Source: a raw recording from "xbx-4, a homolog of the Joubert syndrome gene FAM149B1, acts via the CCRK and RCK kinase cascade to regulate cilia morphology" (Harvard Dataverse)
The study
The authors study XBX-4, the worm homolog of the Joubert syndrome protein FAM149B1, in sensory cilia. The deposit holds GFP time-lapses of amphid, phasmid and AWA cilia in wild type and in mutants of dyf-18 (the worm CCRK kinase), with kymographs and particle velocities.

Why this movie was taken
It is one of the wild-type phasmid recordings, made to look for protein movement along cilia and to compare with dyf-18. All recordings were deposited, including ones filed as not moving or discarded, so movement should not be assumed. It shows a live worm's tail. Grey is XBX-4::GFP, expressed from the xbx-4 promoter (promoter and tag order inferred from the file name); dendrites and tissue autofluorescence may also appear, and nothing is labelled. One focal plane, full field, 512 x 512 px at 0.133 µm per pixel (about 68 µm wide); 284 frames, 0.301 s apart, 0 to 85.1 s. No stimulus recorded; age, immobilisation and orientation unknown. Lightly smoothed, fixed contrast with gamma 0.5 (bright spots may clip), no bleach correction. Probably motion-aligned before deposit, so shifting black edges and whole-image jumps or rotations can be artefacts.

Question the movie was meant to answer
Where is XBX-4::GFP in wild-type phasmid cilia, and does any of it move along them?

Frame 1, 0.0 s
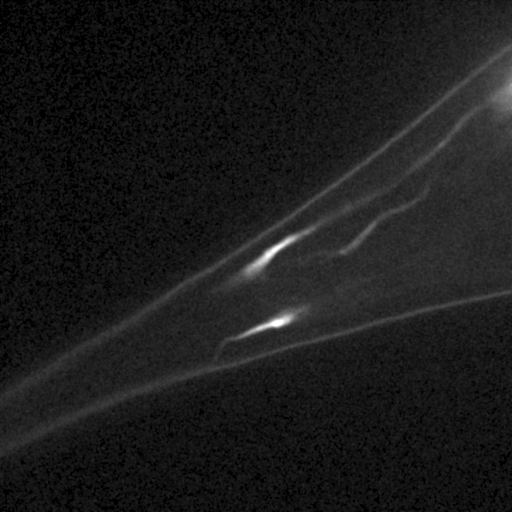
The phasmids are paired sense organs in the worm's tail, each housing the ciliated endings of two chemosensory neurons, PHA and PHB. Each neuron sends a dendrite backward from its cell body, and the dendrite ends in a cilium several micrometres long, set in a channel made by sheath and socket cells that opens through the cuticle. In other work, kinesin-II and OSM-3 carry intraflagellar transport trains toward ciliary tips and dynein returns them, at roughly 0.5 to 1.5 µm/s. Such trains would advance about 0.15 to 0.45 µm per frame here. The recording asks whether XBX-4 travels this way, giving a wild-type baseline for losing the kinase DYF-18.

At the start, XBX-4::GFP is strongly concentrated in two elongated endings, probably the left and right phasmids, each about 9 to 11 µm long. One connects through a fainter dendrite to a bright, out-of-focus region, probably cell bodies. The other is brightest in a swelling at its body-facing end, probably the ciliary base, and tapers toward the tail; the thin bent line beyond it, reaching the body wall, may be the channel's cuticle. The wavy line between the endings could be another dendrite or autofluorescent tissue. PHA and PHB are not resolved, and one frame cannot separate moving from stationary protein.

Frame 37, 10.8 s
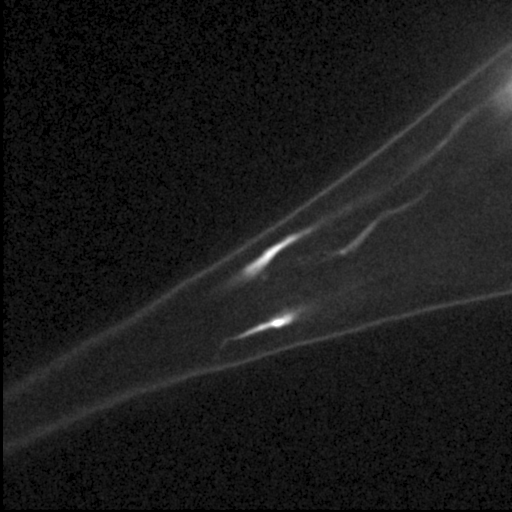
Both phasmid endings hold their XBX-4::GFP in nearly the same pattern over these 11 s. In the sharper ending, the probable ciliary base remains the brightest site and the signal still tapers toward the tail, while the whole ending dims by about 8%, probably through bleaching or focus. At the speeds known for intraflagellar transport, a train could cover 5 to 16 µm in this time, about the length of an ending or more. Followed frame by frame along the taper, however, the small brightness fluctuations do not yet advance together in either direction beyond what chance would give. Much of the protein is therefore held in place, probably at the base, or outward and return traffic balance. Trains carrying only a few percent of the local signal would be hard to recognise in so short a stretch, so transport is not ruled out.

The thin bent extension near the body wall and the front end of the wavy process both look fainter, probably from a slight focus change or worm movement rather than protein loss. The extension could also be a dim distal cilium, not only channel cuticle.

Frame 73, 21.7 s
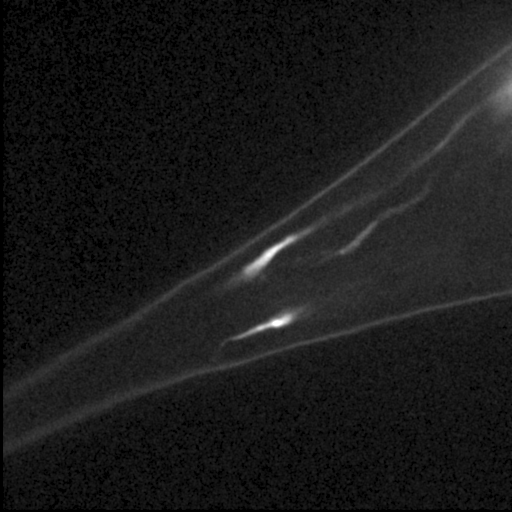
XBX-4::GFP now moves tipward in the sharper phasmid ending, while its overall distribution stays steady. Small brightness fluctuations, a few percent of the local signal, travel along the taper from just beyond the probable ciliary base toward the tail at about 0.6 to 0.7 µm/s. That is the speed range of anterograde intraflagellar transport in worm cilia, so some XBX-4 probably rides outward on kinesin-driven trains, although no train marker is present to confirm it. No return movement rises above noise. The base stays brightest and the taper keeps its shape, so these trains add little to a large pool that is either retained or replaced as fast as it leaves.

Some signal also lies on the body-facing side of the bright spot, fading as it goes. This is probably the end of the dendrite just before the cilium, or the base of the second neuron (PHA or PHB) at a slightly different depth.

The bent extension brightens and dims over a few seconds, and the front end of the wavy process is visible again. Their recovery supports small focus shifts rather than protein loss.

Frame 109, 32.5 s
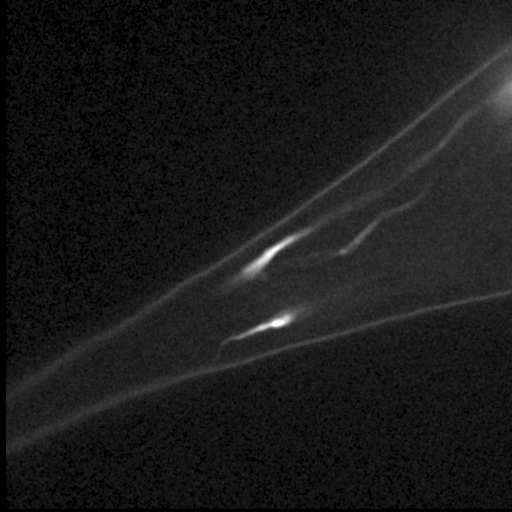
Tipward movement of XBX-4::GFP continues in the sharper phasmid ending, at about 0.5 µm/s, while the large pools in both endings stay where they were. The travelling signal is weaker than in the previous interval but still above chance, and return movement is not resolved. Traffic and a steady pattern are compatible: each probable train carries only a few percent of the local protein, so the probable ciliary base stays brightest and the taper keeps its shape as they pass. Because the brightest spot is clipped, exchange inside it could go unseen.

The bent extension is clearer now and joins the tapered end without a gap before turning to the body wall. That continuity fits a distal cilium at least as well as channel cuticle, while the clearer view is probably a slight focus change.

A very faint streak runs forward from the sharper ending for several micrometres, probably its own dendrite slightly out of focus. If so, the wavy process is less likely to be that dendrite, though it could still belong to another neuron or be autofluorescent tissue.

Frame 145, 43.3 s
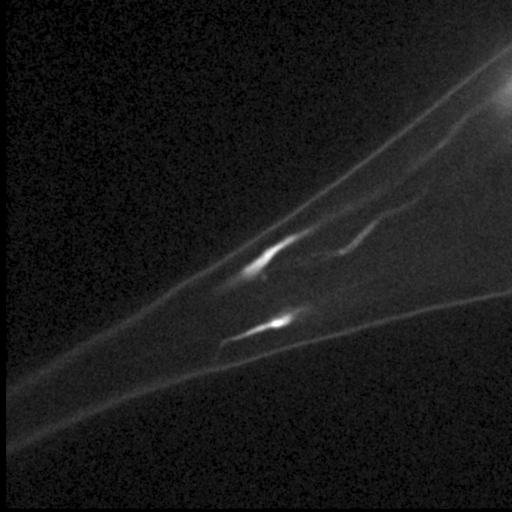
XBX-4::GFP keeps moving tipward along the sharper phasmid ending, at about 0.5 µm/s, as faint travelling fluctuations. No return traffic is resolved, and protein does not build up at the tip. The probable ciliary base remains brightest, but this ending has begun to dim, its base losing about a tenth of its signal over these 11 s.

The other ending changes differently. Its body-facing part fades while its tailward part brightens, moving the centre of its signal about 0.3 µm toward the tail, with almost no change in the total. No travelling fluctuations are detected along it. A slow shift of this kind could be protein moving outward, but the small spur beside it becomes clearer at the same time, so a slight tilt that brings the tailward part into focus is the likelier cause. The spur could be part of another neuron's ending, but it is too faint to assign. A faint tail continues from the bright part toward the tail tip, probably the more distal cilium.

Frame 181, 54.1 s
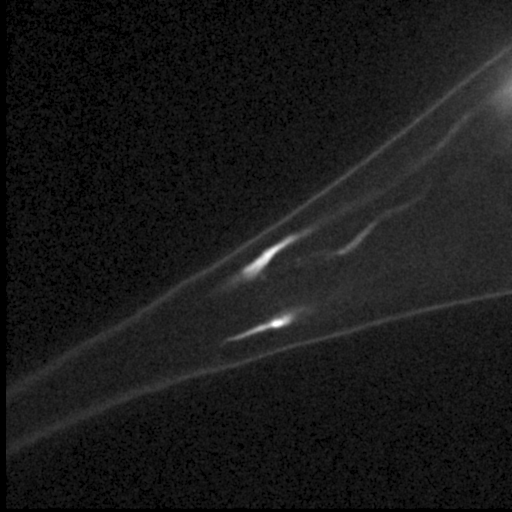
The sharper phasmid ending continues to send XBX-4::GFP tipward, now among the clearest such movement so far. A prominent pulse leaves the region just beyond the probable ciliary base at about 46 s and runs along the taper at roughly 0.7 µm/s, fast enough to cross several micrometres before it fades into the noise. Directed outward transport on kinesin-driven trains remains the best explanation, since simple diffusion would spread a pulse rather than carry it forward. Return movement is still not resolved.

The same ending is dimming: its total has fallen to about 78% of the starting level, while surrounding tissue has lost only about 9% and the other ending about 4%. Bleaching contributes, but the difference suggests that this ending is also tilting out of focus. In the other ending, signal again shifts tailward by about 0.2 µm.

The outer part of the bent extension, visible at 52.3 s, has almost vanished by 54.1 s. So brief a change in a faint structure says little about transport.

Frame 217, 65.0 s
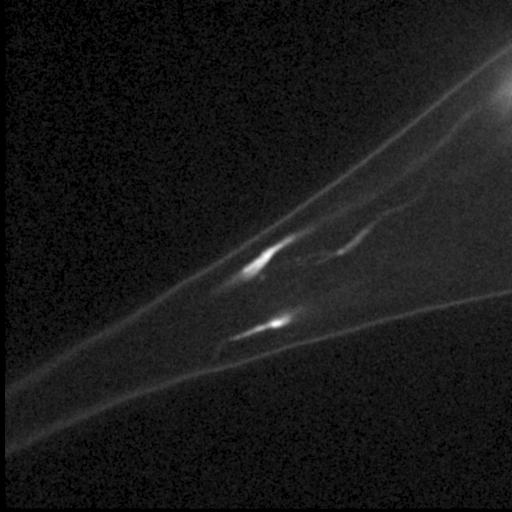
XBX-4::GFP still moves tipward in the sharper phasmid ending, but the signal is weaker in this interval and only just above chance, with a speed near 0.8 µm/s. The pool at the probable ciliary base remains the brightest in this ending, yet it keeps dimming and is now about a third below its starting level. Because that spot was clipped earlier, the true loss is probably larger. Such a loss is too one-sided to be bleaching alone, since the other ending keeps nearly all its light, and tilt probably accounts for much of the difference.

The other ending again gains signal toward the tail and loses it toward the body, its centre shifting by about 0.2 µm. Its distal tail brightens slightly, consistent with the same tilt.

The bent extension comes and goes within seconds and is distinct again at 65.0 s, reaching toward the body wall. It is short enough for a train to cross in a few seconds, so its flicker could include transport as well as focus changes.

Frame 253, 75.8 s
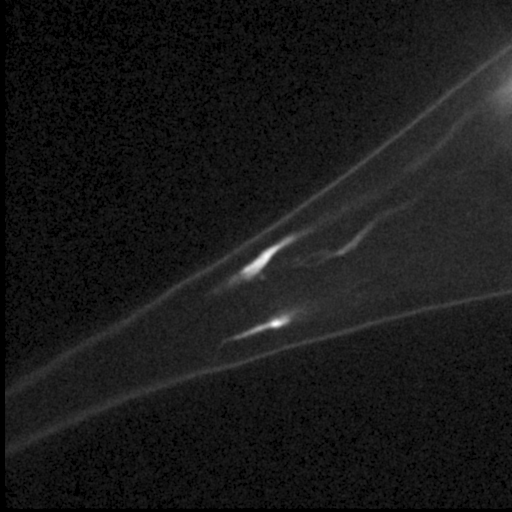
Tipward XBX-4::GFP movement is again clear in the sharper phasmid ending, at about 0.5 to 0.6 µm/s, with no return movement resolved. Some of the protein is therefore travelling, and the stable taper is not simply an immobile pool. Return traffic must exist in some form if protein is not accumulating at the tip, but it could be too small, too fast or too spread out to detect here, or the protein could come back by diffusion.

Both endings now change little in brightness. The sharper one loses only a few percent of its starting signal over this interval, and the other's tailward shift has nearly stopped, as expected if the tilt has settled.

The bent extension continues to flicker and can still be traced faintly toward the body wall at 75.8 s. The wavy process shows a faint looped or split tailward end. Lying between the two phasmids, it could be autofluorescent tissue such as the rectal lining rather than a single dendrite, but this remains a guess.

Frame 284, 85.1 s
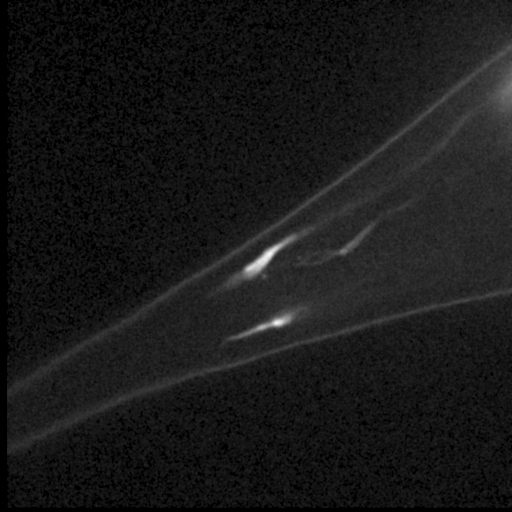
The sharper phasmid ending finishes the recording still moving XBX-4::GFP tipward, at about 0.5 to 0.6 µm/s. Over 85 s these outward fluctuations run from just beyond the probable ciliary base through the taper and into the first part of the bent extension. They advance at about 0.4 µm/s near the base and 0.6 to 0.7 µm/s farther out. In other work on PHA and PHB, kinesin-II also starts slowly in the transition zone and speeds up beyond it (PMC11043347). The movement therefore probably reflects anterograde intraflagellar transport of a small share of XBX-4, beside a much larger pool that is retained or exchanges in balance. Return transport is not detected, although weak trains would be missed.

The pool is not constant in brightness: this ending has lost about a third of its signal, while the other has kept nearly all of its own but shifted it about 1 µm tailward, probably through tilt plus bleaching.

Signal on the body-facing side of the base forms a short streak, which fits the end of the dendrite. The other ending's spur now looks like a separate dot, and the wavy process again shows its looped tailward end.

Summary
The phasmids are paired tail sense organs in which PHA and PHB each extend a dendrite backward to a cilium. In other work, kinesin-driven trains build and maintain such cilia, about 8 µm long (PMC11043347), and dynein returns them. Here XBX-4::GFP marks two endings, probably the left and right phasmids, and a fainter dendrite leading to probable cell bodies. In the sharper ending, the swelling at the probable ciliary base stays brightest and signal thins over about 6 µm toward the tail. From about 11 s onward, faint fluctuations of a few percent travel tipward along this taper at about 0.5 to 0.7 µm/s, slower near the base. No return movement is resolved, and no tipward movement is found in the other ending. The sharper ending loses about a third of its brightness, while the other keeps its total but shifts about 1 µm tailward, probably through bleaching plus a slow tilt. A bent extension beyond the taper flickers throughout. Most XBX-4 is therefore retained or in balanced exchange, and a small share moves.

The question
The movie answers much of the question. XBX-4::GFP is concentrated in the phasmid endings, with weaker dendritic signal. Calling the bright swelling the ciliary base is an inference, because no base, transition-zone or axonemal marker is present, and PHA and PHB are not resolved. Some XBX-4 does move: followed frame by frame, signal in the sharper ending advances steadily toward the tip, well above chance over the whole recording, whereas the body wall, wavy process and dendrite show nothing comparable. The speed fits anterograde intraflagellar transport, but a train marker imaged together with XBX-4 would be needed to prove it. Another wild-type recording shows similar tipward movement, near 0.8 to 0.9 µm/s, in its outermost stretch. Return transport remains open, since trains of about 5% of the local signal would be missed here. Comparison with *dyf-18* needs several worms of each genotype with equally sharp cilia.

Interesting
1. The two endings differ. One is brightest at its body-facing swelling and shows tipward traffic; the other broadens tailward, drops to a dim tail and shows none, although sharp trains of 3 to 5% of its signal should have been detectable. The cause could be tilt, blur or overlap of two neurons. Z-stacks with transition-zone and PHA- or PHB-specific markers would test it.

2. Tipward movement continues into the first part of the bent extension, which favours a distal cilium with little XBX-4 over channel cuticle there. Its outermost part remains unresolved. Confidence is moderate for the first part and low beyond. An axonemal tubulin marker and an untagged worm would distinguish these.

3. The wavy process between the phasmids shows a split or looped tailward end. It may be rectal lining, or less likely a dendrite such as PQR's, whose tip joins the left phasmid (PMC3176756). Confidence is low. Imaging untagged worms and a PQR marker would test both.

